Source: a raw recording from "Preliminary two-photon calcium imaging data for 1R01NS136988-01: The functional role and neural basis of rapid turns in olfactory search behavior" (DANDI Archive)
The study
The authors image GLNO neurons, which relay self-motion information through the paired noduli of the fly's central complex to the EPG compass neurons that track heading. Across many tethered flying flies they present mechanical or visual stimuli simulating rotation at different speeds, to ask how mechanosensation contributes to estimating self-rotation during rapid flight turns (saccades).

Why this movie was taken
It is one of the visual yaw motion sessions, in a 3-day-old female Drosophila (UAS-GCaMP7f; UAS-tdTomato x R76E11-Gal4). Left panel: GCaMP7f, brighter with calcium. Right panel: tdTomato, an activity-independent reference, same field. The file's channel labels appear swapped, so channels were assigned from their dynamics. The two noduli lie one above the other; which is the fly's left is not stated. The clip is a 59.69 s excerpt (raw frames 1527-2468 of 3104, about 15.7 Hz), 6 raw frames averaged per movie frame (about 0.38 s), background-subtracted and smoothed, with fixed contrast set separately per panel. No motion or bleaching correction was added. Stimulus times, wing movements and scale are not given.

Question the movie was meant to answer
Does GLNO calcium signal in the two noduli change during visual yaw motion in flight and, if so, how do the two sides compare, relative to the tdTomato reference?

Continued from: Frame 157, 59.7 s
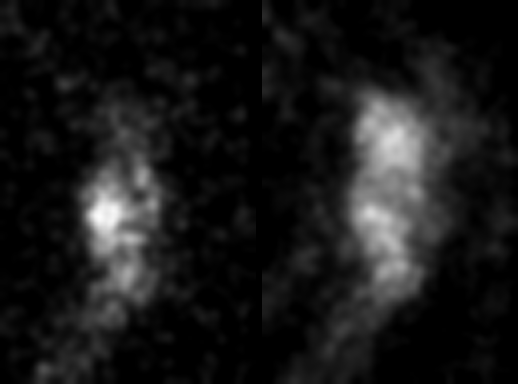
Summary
GLNO neurons carry self-motion signals from the lateral accessory lobe and gall into the nodulus on their own side (PMC6283239). In other work, their PEN partners there are excited by turns in one direction, flip-flop between the noduli and shift the EPG heading estimate (PMC5440168), so a difference between the noduli can encode turn direction and speed.

Here the GLNO terminals alternated repeatedly between one-sided calcium bouts. The lower nodulus led at 0 s, the upper at 2.3–3.1 s and the lower again at 6.1 s. Bouts ranged from a fraction of a second (lower, 13.4 and 23.3 s) to several seconds (lower, about 29–34.5 s, in pulses; upper, about 38–41 and 50.5–53.2 s). Some ended in a weak, nearly balanced state (7.7, 16.5–17.2, 44.8, 56.2 s), from which either side could be recruited, sometimes the same side twice. Other handovers had no resolved pause (13.0, 14.2, 26.4, 45.5, 58.2 s), and both sides were moderately active at 19.1–19.9 s. The lower nodulus was active again at the end. Separate, signed turn signals probably drive this pattern; strict opponent inhibition found only inconsistent support.

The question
The movie answers this largely. GLNO calcium clearly changes during the session, over a four- to fivefold range of GCaMP7f, and the two noduli mostly change in opposite directions (correlation about −0.7): the lower dominates at 0, 45.5 and 59.7 s, the upper at 14.2 and 40.6 s, and both are weak around 17 s. tdTomato varies by only 10–20%, and it follows GCaMP7f in the same nodulus, which fits a little GCaMP7f light leaking into the reference better than focus shifts. Activity therefore explains the swings. This movie alone cannot show that visual yaw is the cause. Across four flies recorded during visual yaw, however, the lead changes sides at similar session times, but not in a fly given mechanical stimuli, so a common visual sequence probably drives much of the signal. Which direction excites which side, and whether the fly's evoked turn attempts contribute, stay open without stimulus, wing and side records.

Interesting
1. The upper-minus-lower signal is shared across flies at matched session times (mean pairwise correlation about 0.54), including a brief upper burst at 45.2 s here that recurs in another fly. This assumes the sessions ran the same program from the same start. Confidence: moderate to high. Abrupt bursts at 23.0 and 57.0 s also coincide with sideways shifts of the brain, so visually evoked turn attempts may add a motor component. Test: align the calcium difference with stimulus velocity and wing-stroke records.

2. Handovers vary: some pass through quiet, some are immediate, and one passes through shared activity (19.1–19.9 s). The two sides may receive separately timed inputs, with at most partial opponency. The variation is clear, but the mechanism is uncertain given averaging and indicator decay. Test: image faster, vary the gaps between opposite rotations, and silence candidate inhibitory inputs.

3. Each nodulus has its own active neurite. Calcium in the tract leaving the lower nodulus rises and falls with lower terminals, whereas a fine neurite reaching the upper nodulus from the opposite end follows upper terminals. These are probably the input axons from the two sides of the brain, so the alternation is already present before the signal reaches the noduli. Confidence: moderate to high. Test: trace single labelled GLNO neurons and image both gall and nodulus.

